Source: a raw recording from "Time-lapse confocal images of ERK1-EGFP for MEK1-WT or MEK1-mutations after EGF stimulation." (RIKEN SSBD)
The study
HEK293 lines stably expressing HA-tagged MEK1 (wild type, the RASopathy-associated F53S mutant or the cancer-derived K57N mutant) and fluorescently tagged ERK1 were treated with EGF and imaged for about 30 min. MEK1 phosphorylates ERK; where ERK1 lies, cytoplasm or nucleus, is used as the readout of pathway activity. There is one field per genotype, each recorded on a different day, and no unstimulated recording.

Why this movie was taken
It is the wild-type MEK1 control. Grey is ERK1-EGFP fluorescence; there is no separate nuclear or membrane marker. 21 frames, one every 1.5 min, 0 to 30 min by file timestamps. The moment of EGF addition is not recorded (inferred at or near the start); the dose is inferred to be 5 ng/mL. One focal plane, 20x/0.75 objective, listed as confocal but possibly widefield. Pixel size is uncertain (0.26 or 0.4 µm). The frames are cropped to 1000 x 960 px, with one fixed contrast and gamma 0.65, so the brightest pixels clip; there is no registration or bleach correction. Brightness is not comparable between movies.

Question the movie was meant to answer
In cells with wild-type MEK1, does the distribution of ERK1 between cytoplasm and nucleus change during the 30 min of recording with EGF, and if so when, and in which cells?

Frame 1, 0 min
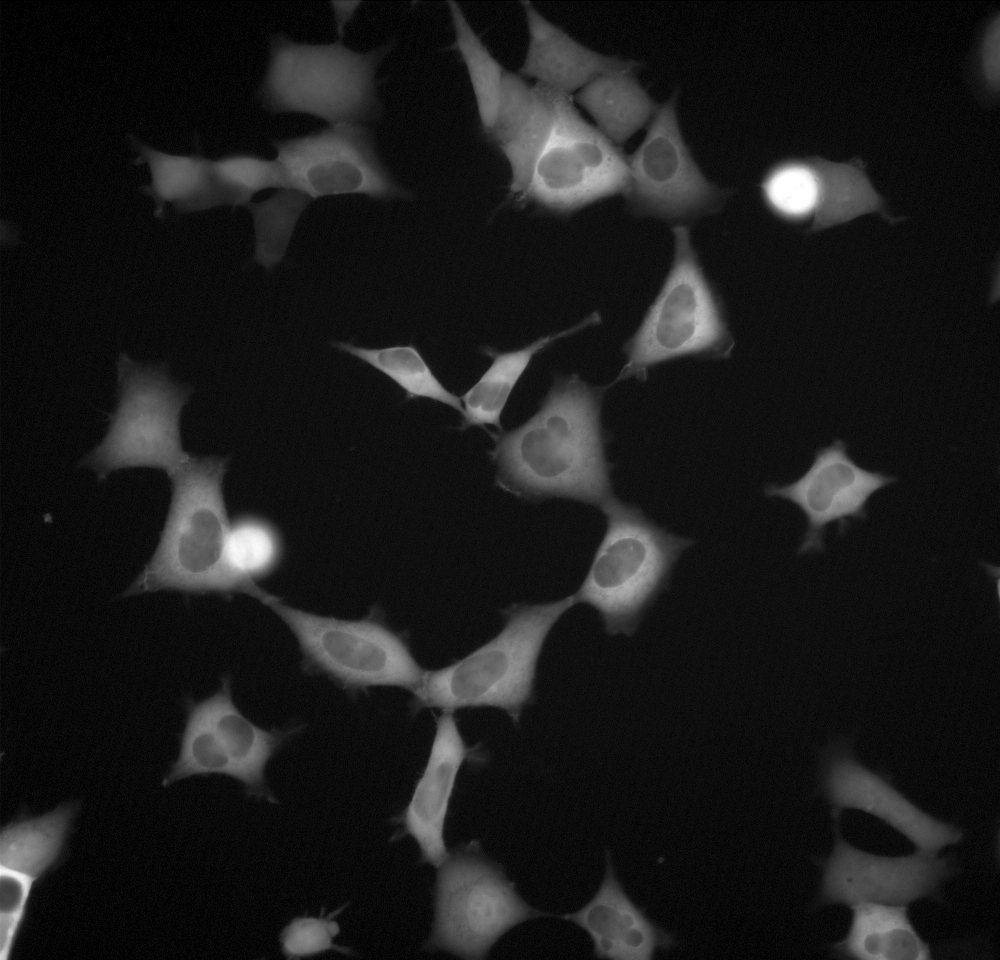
These HEK293 cells carry the last steps of the EGF pathway: the EGF receptor activates Ras, then Raf, MEK1 and finally ERK, which MEK1 phosphorylates. From other work, resting ERK is held in the cytoplasm largely by binding MEK1, which carries a nuclear export signal. Phosphorylation loosens that grip, and ERK enters the nucleus to act on transcription factors until phosphatases and renewed binding to anchors return it. The experiment asks whether EGF drives this shift when MEK1 is wild type. ERK1 location is an indirect readout, since it does not report phosphorylation itself.

About half of the cells hold ERK1-EGFP mainly in the cytoplasm: their nuclei, several lobed or apparently paired, stand out as darker, sharply bounded ovals. The nuclei are not empty, so exclusion is partial. This fits a pathway at low activity, or one that EGF has not yet had time to move; without an unstimulated recording I cannot separate these. The HA-MEK1 probably strengthens the retention by adding anchor.

The cells already differ. Several, including some in the upper clusters, show no clear nuclear boundary, probably because their ERK1 is evenly distributed. In the triangular cell at the bottom the nucleus is already brighter than the cytoplasm, with darker nucleolus-like spots inside it; cell thickness there may add to this, but ERK1 is not excluded. The intensely bright, round cells are probably mitotic or detaching, and clipping makes their ERK1 distribution unreadable.

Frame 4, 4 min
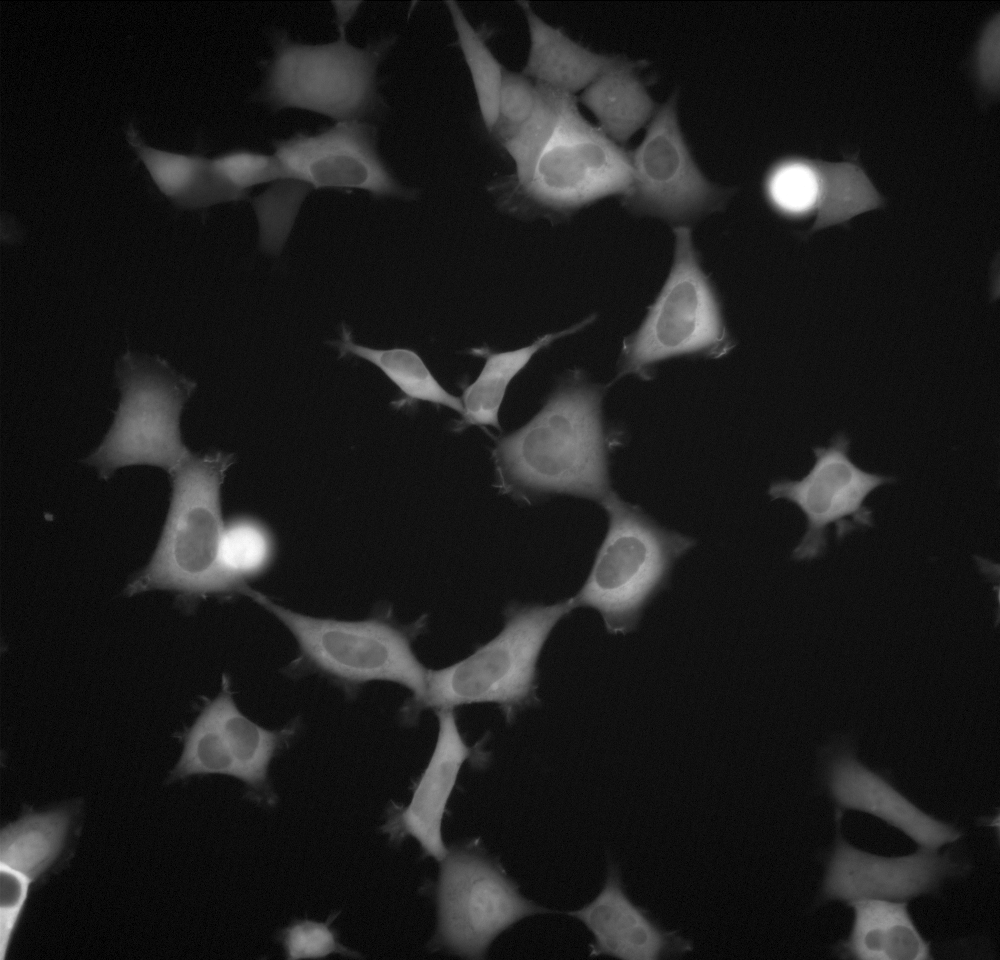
The cells have begun to respond, at their edges and in their nuclei together. Small fans and spikes were present from the start; by 4 min many enlarge or ruffle: the isolated star-shaped cell gains lobes, and a cell in the upper cluster spreads a thin fan. In other epithelial cells, EGF receptors drive such ruffling within minutes through PI3K and Rac, so EGF has probably reached the cells; this favours the view that the first frame caught them before, or just after, addition.

ERK1 is starting to move inward in some cells. The nuclei of the large lobed-nucleus cell, the bright upper-cluster cell and its right-hand neighbour now differ less from their cytoplasm, consistent with MEK1 phosphorylating ERK1 and releasing it to enter. A small dim cell in the upper cluster, whose nucleus could not be seen at first, now shows it slightly brighter than the cytoplasm, so ERK1 there has passed the even point. Loss of focus cannot explain a nuclear outline both fading in one cell and appearing in another. Others, such as the oval-nucleus cell just below the lobed one and the two elongated cells, still exclude it clearly.

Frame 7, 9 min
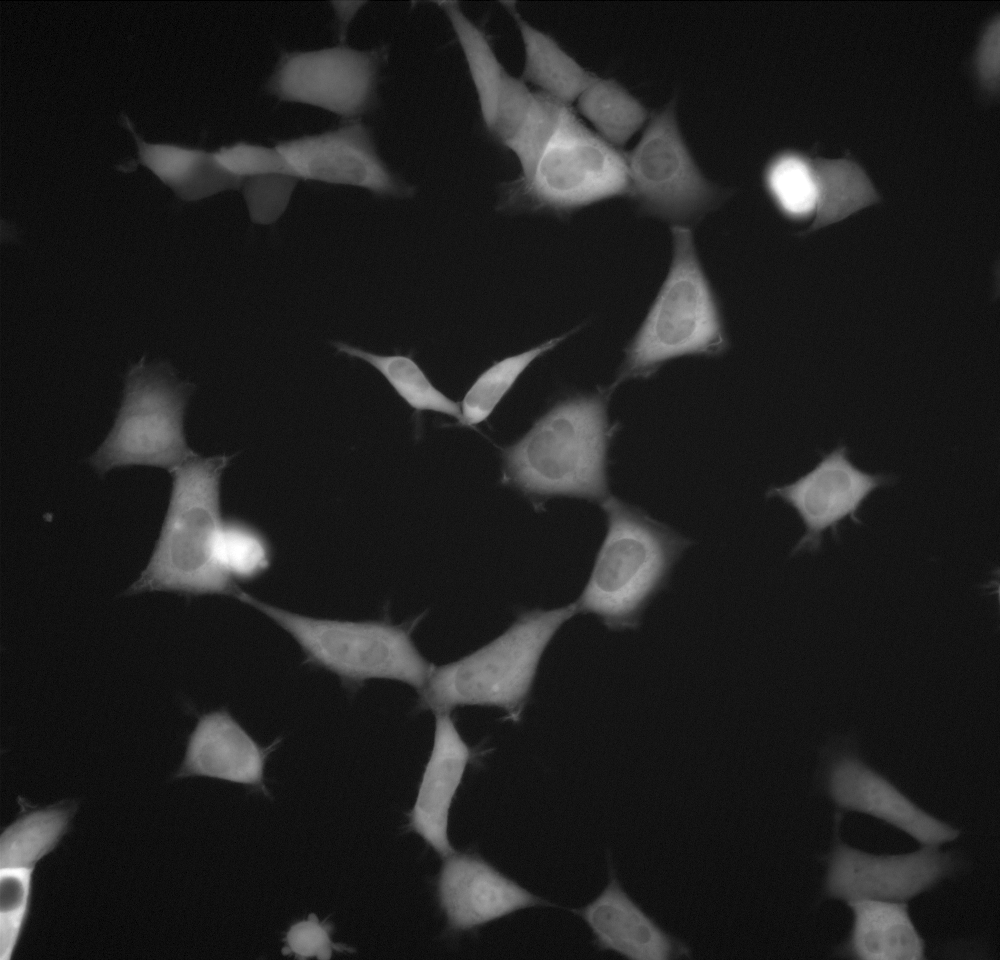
ERK1 has moved into the nuclei of most readable cells, peaked there at about 6 to 7.5 min, and is already leaving some by 9 min. In nine readable cells whose nuclei began darker than the cytoplasm, the median nucleus-to-cytoplasm brightness ratio rose from about 0.7 to 1.1 at the peak. In the two elongated cells joined end to end, the nuclear outline almost vanishes at 7.5 min; darker patches inside are probably nucleoli that ERK1 does not enter while it fills the nucleoplasm around them. Cells that began even or nuclear go further: nuclei of the triangular cell at the bottom, several upper-cluster cells and the dim cell near the upper left become plainly brighter than their cytoplasm at 6 min. Some cells thus reach true nuclear accumulation, while those that began with exclusion mostly equalize. This fits MEK1 phosphorylating ERK1 and loosening its cytoplasmic retention.

The response is uneven. The oval-nucleus cell below the lobed one has only weakened its exclusion, and the very bright cell at the lower-left edge still excludes ERK1 strongly. In the lobed cell, the bright upper-cluster cell and the thin V-shaped pair, nuclei darken again by 9 min while the bright nuclei of other cells fade, which points to early ERK1 return rather than refocusing.

Many cells also contract between 6 and 9 min: ruffles recede, margins pull in, and the combined footprint shrinks by roughly a tenth, clearly in the two-nucleus and triangular cells. Actomyosin pulling downstream of the receptor could do this, but nothing here reports it.

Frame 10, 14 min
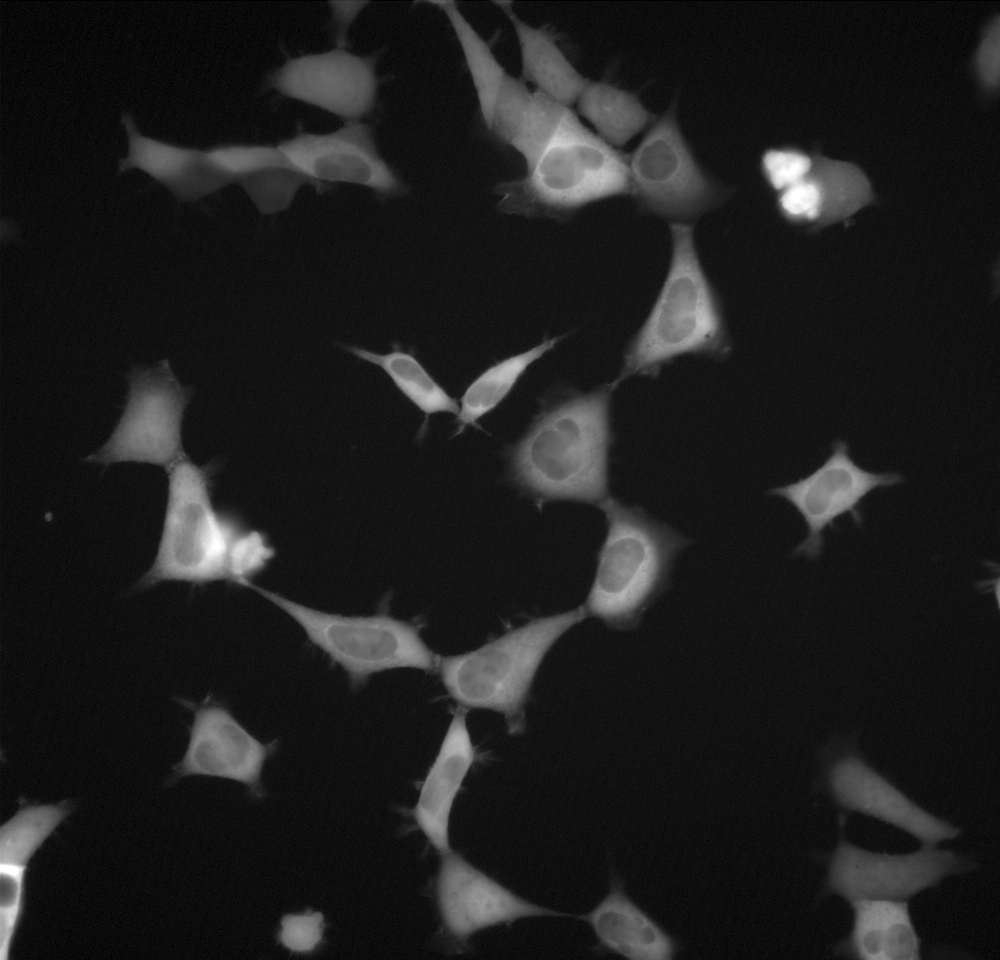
ERK1 is leaving the nucleus in most readable cells, so the nuclear entry was a transient pulse. Return is staggered. In the lobed cell, the V-shaped pair and the star-shaped cell the nuclei were already dark again by about 9 min and now change little; in the two elongated cells joined end to end, nuclei that nearly matched the cytoplasm regain a darker outline by about 10 min and are clearly darker by 12 to 14 min. The triangular cell at the bottom returns from the other side: its nucleus, plainly brighter at 6 min, loses its sharp bright border but stays somewhat brighter than the cytoplasm, so it has come back toward its own starting state. The oval-nucleus cell keeps more ERK1 in its nucleus than at the start.

Feedback damping Ras and Raf, phosphatases, and rebinding of unphosphorylated ERK1 to MEK1 could all drive the return, but location alone cannot show dephosphorylation. In PDGF-stimulated fibroblasts, GFP-ERK1 left the nucleus after a peak within 10 min although ERK activity there stayed high, which was explained by ERK releasing its nuclear substrate anchors (PMC4023404).

The bright rounded cell at upper right furrows at 9 to 10 min and splits into two blebbing masses by 12 min, probably cytokinesis, although apoptotic fragmentation is possible. The bright cell at left also elongates and draws apart into an outer blebbing mass and one lying against its neighbour, which looks like a second division.

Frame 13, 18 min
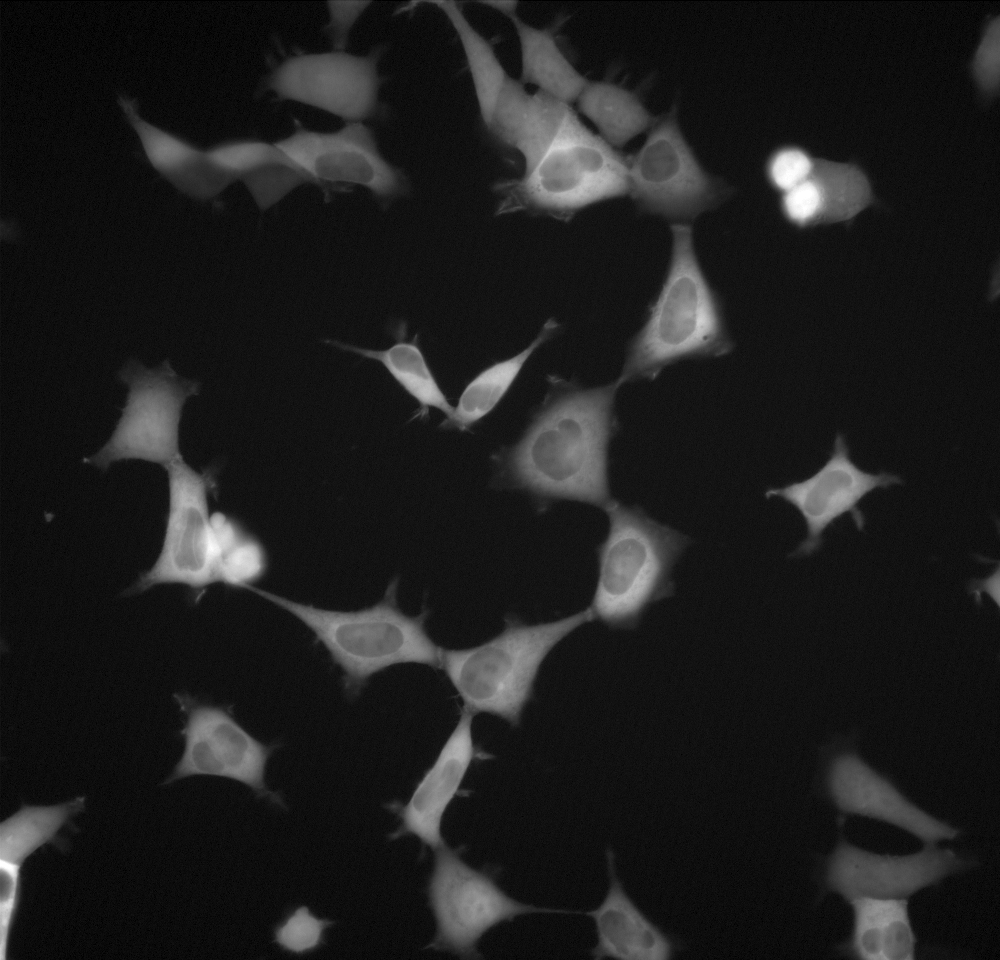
ERK1 keeps drifting back to the cytoplasm, but more slowly, as if nuclear exit is approaching a new balance with entry. In the left of the two elongated cells joined end to end, the nucleus becomes a little darker and more sharply bounded against the cytoplasm. The two-nucleus cell at lower left also shows its nuclei more clearly. Most other readable nuclei, including those of the lobed and oval-nucleus cells, change little, and the oval nucleus remains lighter against its cytoplasm than at 0 min, so its return is incomplete. Anchoring by MEK1 and export probably maintain the exclusion; the balance itself does not tell how much ERK1 is still phosphorylated. The triangular cell at the bottom keeps a nucleus somewhat brighter than its cytoplasm, much as it began.

The two bright masses at upper right lose their blebs and become smooth, similarly sized spheres by 18 min. This favours cytokinesis over apoptosis: in control dividing cells, blebs are largely confined to the poles in anaphase (PMC8065111), and here they subside as the daughters round up. The bright cell at left now shows two separate rounded bodies with a few large blebs, so it too has probably divided.

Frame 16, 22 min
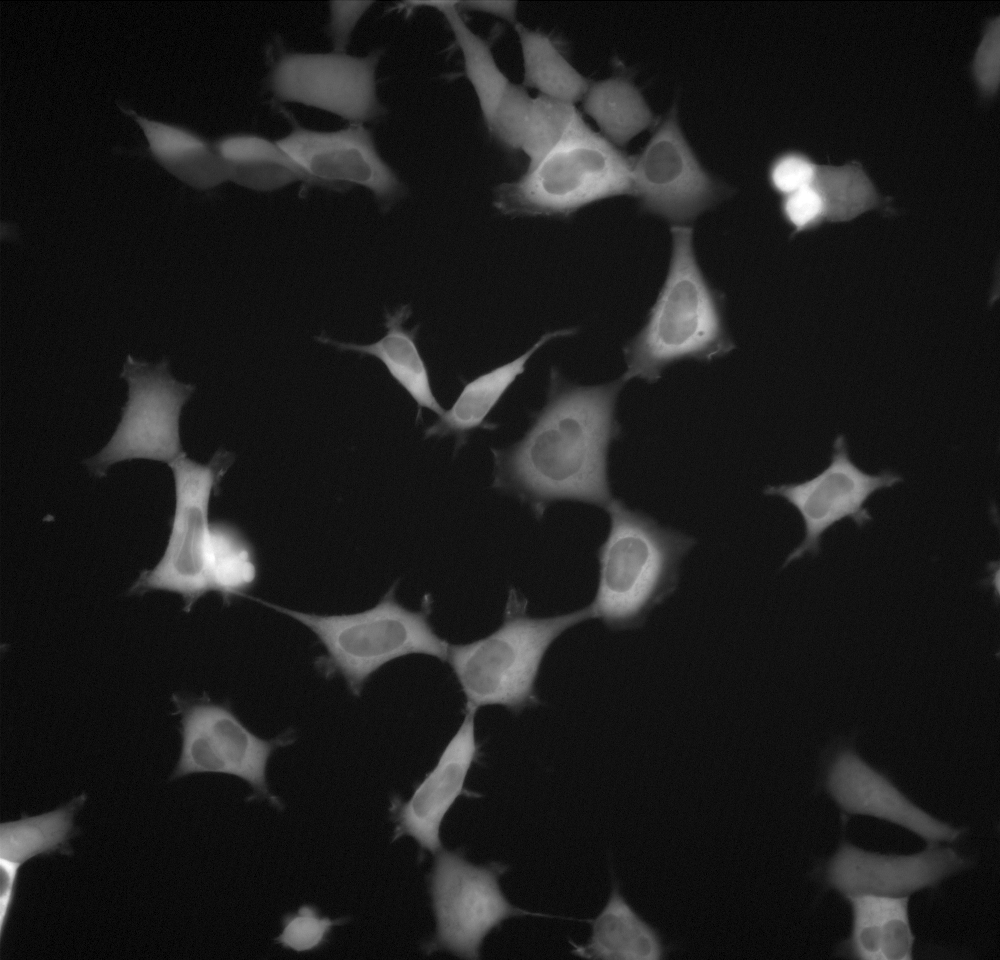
ERK1 has reached a near-steady distribution: nuclear entry and exit now roughly balance, with the cytoplasm favoured in cells that started that way. In both elongated cells joined end to end, and in the lobed, oval-nucleus and star-shaped cells, the nuclei stay darker than the cytoplasm with little further change. No readable cell shows a second nuclear pulse. Low ERK activity would explain this, but cycling that leaves net location unchanged, or active ERK1 no longer held by nuclear anchors, would look the same. The triangular cell at the bottom is readable too: its nucleus stays brighter than its cytoplasm, with darker spots that are probably nucleoli.

The cell edges are active again. The right elongated cell extends a ruffled protrusion from its upper edge by 21 to 22 min, its partner forms small fans, and the V-shaped pair spreads lobes where the cells meet. Protrusion is therefore intermittent rather than a single early transient, and it can proceed without visible ERK1 re-entry, probably through local Rac and actin activity.

The two bodies formed by the bright cell at left bleb again, so their calm was brief. The two smooth spheres at upper right stay paired, still consistent with division, and the lower one puts out a first small tuft.

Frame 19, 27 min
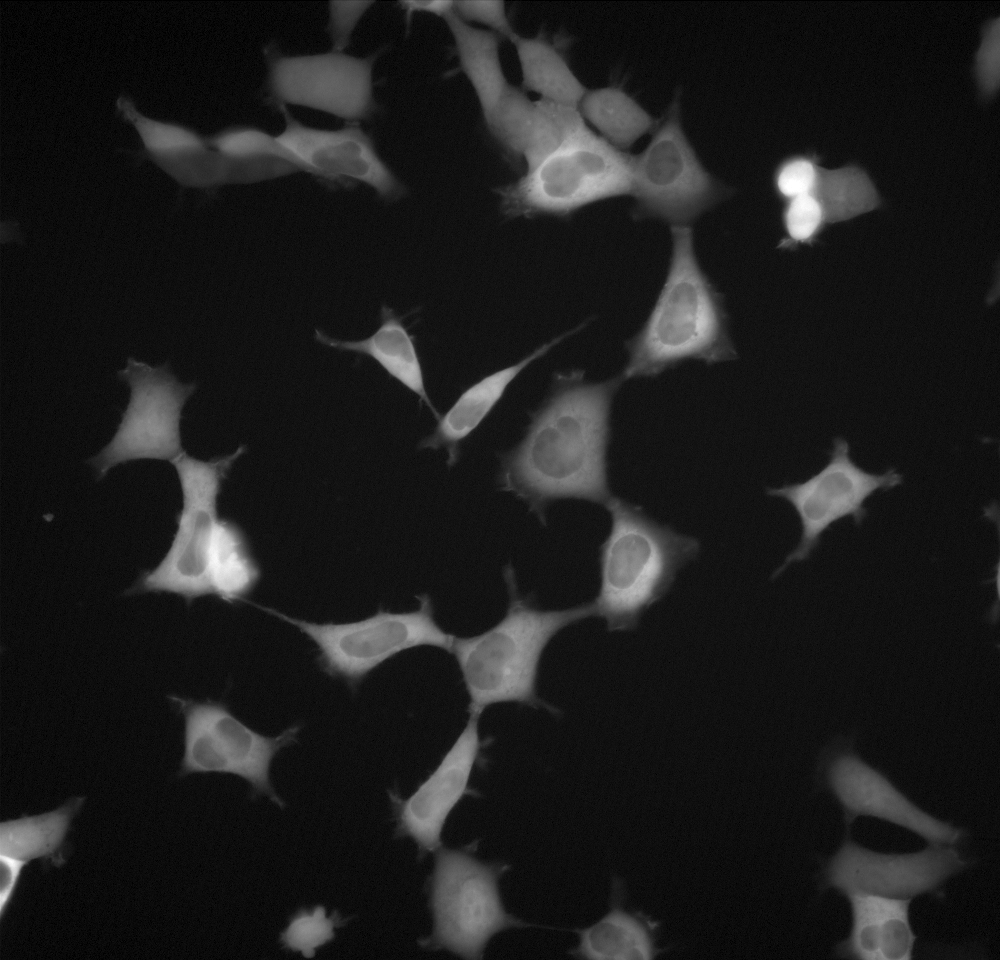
ERK1 is holding its balance, with no sign of a second nuclear pulse. In the lobed, oval-nucleus and star-shaped cells and both elongated cells joined end to end, nuclei stay modestly darker than the cytoplasm. Entry and exit probably continue, but with little net movement. The triangular cell at the bottom keeps its nucleus brighter than its cytoplasm, as it was before the pulse. Its steady state simply lies further toward the nucleus, perhaps because it has less MEK1 anchor for its ERK1, although greater thickness over the nucleus may exaggerate the difference.

The cells keep remodelling their edges despite this steady ERK1. The right elongated cell's ruffle narrows into a longer, thin projection while another grows from its lower corner; its partner withdraws its lower fans. The V-shaped pair stretches its connection as the cell bodies move slightly apart, probably through local adhesion and actomyosin pulling.

The two bright spheres at upper right stay paired while the lower one grows a fringe of spikes at its base, perhaps early daughter-cell respreading. The two bodies of the bright cell at left still bleb against their neighbour.

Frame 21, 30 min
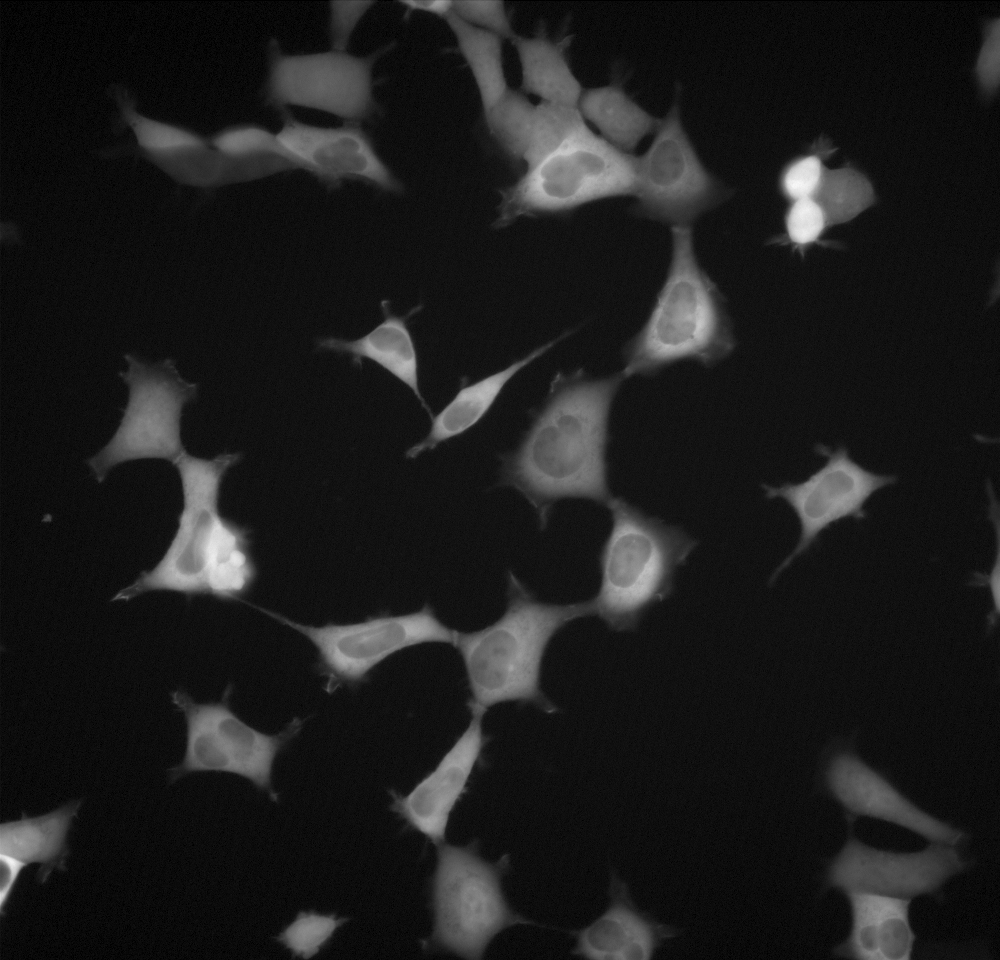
ERK1 ends the recording still favouring the cytoplasm in the cells that began that way: nuclei in the lobed, oval-nucleus and star-shaped cells and in both joined elongated cells stay modestly darker, with no second pulse. In this wild-type MEK1 field, most readable cells therefore made one nuclear shift, rising from about 4 min, peaking at 6 to 7.5 min and largely reversed by 14 min. The lobed and right elongated cells are close to their starting distribution, whereas the oval nucleus remains lighter than at the start. The triangular cell, which passed through true nuclear enrichment, ends as it began, with a nucleus somewhat brighter than its cytoplasm. A transient MEK1 signal followed by feedback and dephosphorylation fits, but location does not measure activity, and without an unstimulated recording EGF cannot be proven as the cause.

The paired bright cells now send spiky protrusions from their opposite, outer ends, first below and then above by 28 min, and the upper one becomes less round. This strengthens the case for daughter cells re-adhering after division. The small blebbing cell at the bottom smooths by 28 min and tapers by 30 min, perhaps also respreading, while the two bodies of the bright cell at left keep blebbing. The right elongated cell withdraws its thin upper projection, so edge remodelling continues without visible ERK1 movement.

